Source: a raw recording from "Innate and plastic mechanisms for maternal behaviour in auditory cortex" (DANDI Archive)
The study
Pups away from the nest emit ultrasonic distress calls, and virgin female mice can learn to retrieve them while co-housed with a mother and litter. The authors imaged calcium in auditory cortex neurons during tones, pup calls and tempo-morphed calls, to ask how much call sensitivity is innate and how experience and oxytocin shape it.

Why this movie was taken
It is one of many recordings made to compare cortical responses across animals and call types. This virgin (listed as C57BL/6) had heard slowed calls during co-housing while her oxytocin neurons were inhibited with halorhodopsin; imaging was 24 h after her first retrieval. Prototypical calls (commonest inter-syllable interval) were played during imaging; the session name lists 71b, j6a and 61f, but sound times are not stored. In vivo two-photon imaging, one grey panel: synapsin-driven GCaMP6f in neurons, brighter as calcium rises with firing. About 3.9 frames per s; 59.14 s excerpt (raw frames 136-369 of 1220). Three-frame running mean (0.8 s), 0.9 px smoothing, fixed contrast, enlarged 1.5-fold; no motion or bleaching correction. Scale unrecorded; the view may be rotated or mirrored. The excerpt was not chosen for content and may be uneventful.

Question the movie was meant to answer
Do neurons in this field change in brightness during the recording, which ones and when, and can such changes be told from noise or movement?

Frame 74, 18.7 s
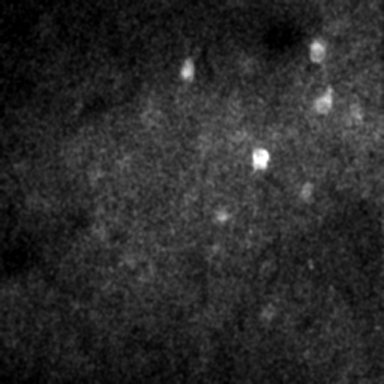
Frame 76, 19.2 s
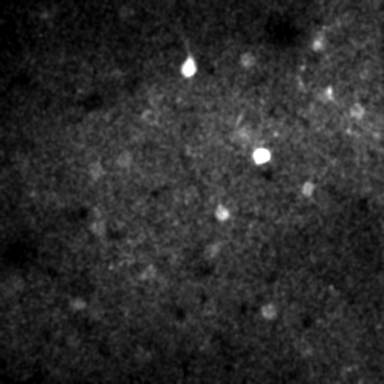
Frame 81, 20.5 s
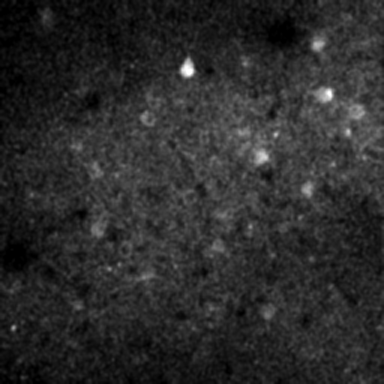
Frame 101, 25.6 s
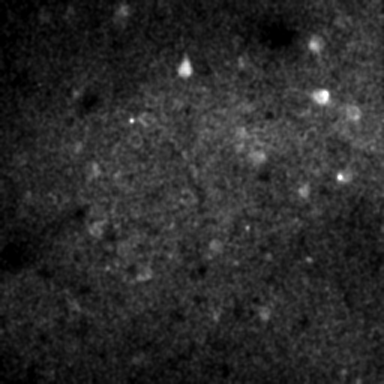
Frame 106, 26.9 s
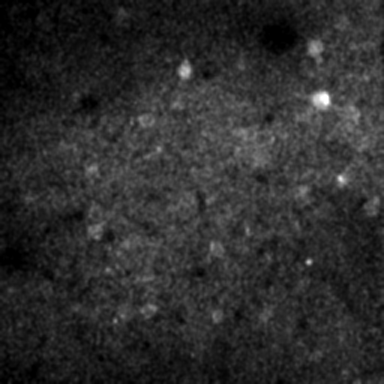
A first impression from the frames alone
Other cells and neurites light up about 1-2 s after several of the tapering neuron's rises. Seen: the mid-field cell and another soma brighten at 18.4-19.2 s, beaded neurites flash at 28.3-28.9 s, the neighbour with short neurites peaks near 38.6 s, and the neighbour then the mid-field cell brighten at 49.4-50.7 s. These times are also about 10 s apart, with different members each time. Inference: a recurring drive, such as sound trials or a network state, may recruit a changing subset after an early-responding cell. Other events (near 13.6, 33.8, 43-44.5 and 54.5 s) fall near the opposite phase, so a second stimulus or plain coincidence is possible. This pattern was picked out after the fact from many events.

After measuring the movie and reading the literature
Delayed followers of a rhythmic neuron: not shown
In one minute of mouse auditory cortex, one neuron made five of its six big rises at the same point of a roughly 10-second cycle, but other cells did not light up 1-2 seconds afterwards more often than chance.

Two limits come first. The sound times are not stored, so no response can be tied to a call, and the clip holds only six cycles of the proposed rhythm.

The first reader saw other cells and fine processes light up after a tapering neuron, about every 10 s. The six brightenings checked are genuine local signals. Their arrangement as delayed followers is not supported.

The strongest part that survives concerns one cell. Five of six large rises of the tapering neuron fall within about one frame of the same point in a 40-frame cycle. Counting smaller rises makes it five of nine, and shuffling the gaps between rises gives p 0.07-0.22, so the claim covers large rises only and is not secure. Independent support comes from recording lengths, all 20 plus a multiple of 40 frames, and from another field in the same mouse, where 44 of 111 events, against 14.7 expected, begin near that point. A repeated pattern across cells is also seen there in this movie without the tapering cell, and in two of four other usable movies. Against it, event counts show no excess at that point in this movie's other cells or in four of five other movies, and the tapering cell loses the rhythm during tempo-altered calls. I put trial-locking of this cell at about 70%.

The followers fail. At 18-19 s the mid-field cell and second soma rise together with the tapering cell within the time resolution, during the clip's largest movement. Movement is known to engage auditory cortex neurons, but behaviour was not recorded here. Across all rises, onsets 0.5-2.5 s later number 23 against 24.1 expected, or 19 against 14.8 without movement (p 0.16). One added follower per rise would have been detected (p 0.007). The named cells' other events fall at scattered points.

Three results lean the other way: the four interior rises alone give p 0.07; two other movies have a late-phase excess, though with heavy movement and no early excess; and a weak excess precedes the tapering cell. A small effect remains possible.

The averaging, clipping and single plane blur order and size; they cannot make a 40-frame rhythm, but a short excerpt invites chance alignments. The nearest paper I opened describes a few reliable cells among weak neighbours after sound training; another describes variable ensembles. Nothing new is established. The full 1220-frame recording and stimulus log would decide.

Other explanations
(a) Sound trials recruit a changing delayed subset after an early cell: about 10%. For: named cells follow by 0.5-2.6 s in two cycles and neurites in a third; late-phase excess in two other movies. Against: main-movie counts at chance; those two movies show no early excess, so no early-then-late order.
(b) Movement or arousal drives the 18-19 s burst: about 65% for that burst only. For: largest displacement, several cells at once; the second soma and upper-right cell also brighten around a movement in rec_15981241. Against: one movement here, no behavioural record; it coincides roughly with a trial start, so a sound-evoked twitch is possible.
(c) Focus artefact: about 5% for all named events. For: the bright cell dims at 19 s. Against: the mid-field cell stays active to 24 s, and most other events occur with shifts under 2 px.
(d) The tapering cell's roughly 10 s rhythm is spontaneous: about 25%. For: gap-shuffle p 0.07-0.22 and loss of rhythm in rec_15981241. Against: shared raw-frame phase with rec_15981235.
(e) A second stimulus at the opposite phase: about 5%. There is a weak broad excess before the tapering cell (R 0.186, p 0.034, preferred phase 37.6; -3 to -1 s, p 0.03-0.05 uncorrected), but no sharp second peak.

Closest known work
Nearest opened: PMC7459331: about 5-7% of layer 2/3 auditory neurons respond reliably trial by trial to a trained sound while most neighbours respond weakly. Same: one reliable cell among irregular ones. Differs: trained artificial sounds, known sound times, many trials.
PMC6737089 (opened): spontaneous and tone-evoked ensembles in mouse A1 are highly variable. Same: changing subsets. Differs: tones, no leader cell.
PMC13326863 (opened): spontaneous or sound-triggered twitches are represented by subsets of auditory cortex neurons; relevant to the 18 s burst, but behaviour was not recorded here.
PMC10499203 (opened): locomotion alters ongoing auditory cortex activity heterogeneously.
PMC5830453 (opened): sparse, heterogeneous responses to natural calls, electrophysiology.
PMC8387235 (opened): pup-call responses during co-housing by single units and photometry; no delayed followers in the passages read.
PMC2214813 (not opened, abstract title and opening only): sparse sound representation.
What is left as new: nothing established. Delayed changing followers would be the new part, and they were not shown.

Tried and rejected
Population locking in the main movie: R 0.186, p 0.034, but preferred phase 37.6, before the tapering cell, and the best-fit period is 43, not 40. Locking in rec_15981241 (R 0.37) is mostly two flashes of one deep arbor counted as many ROIs. That arbor is not the main movie's neurite flash (correlation 0.01-0.02, against 0.34 between its own flashes). The per-ROI list in a check is uncorrected and not used as proof. The a check p of 0 for rec_15981227 is an empty-data artefact. A check printed nothing and was rerun as a check.

DATA HANDLING: a single optical plane cannot exclude depth changes. The three-frame mean smears onsets by up to a frame, so orders under about 0.3 s are unresolved. Fixed contrast clips 32% of the tapering cell and 38% of the mid-field cell pixels at frame 76, which biases half-rises early and hides peak size. No near-duplicate frames were found. Averaging or excerpting cannot create a 40-frame rhythm, but a 59 s excerpt with six cycles can produce chance alignments.

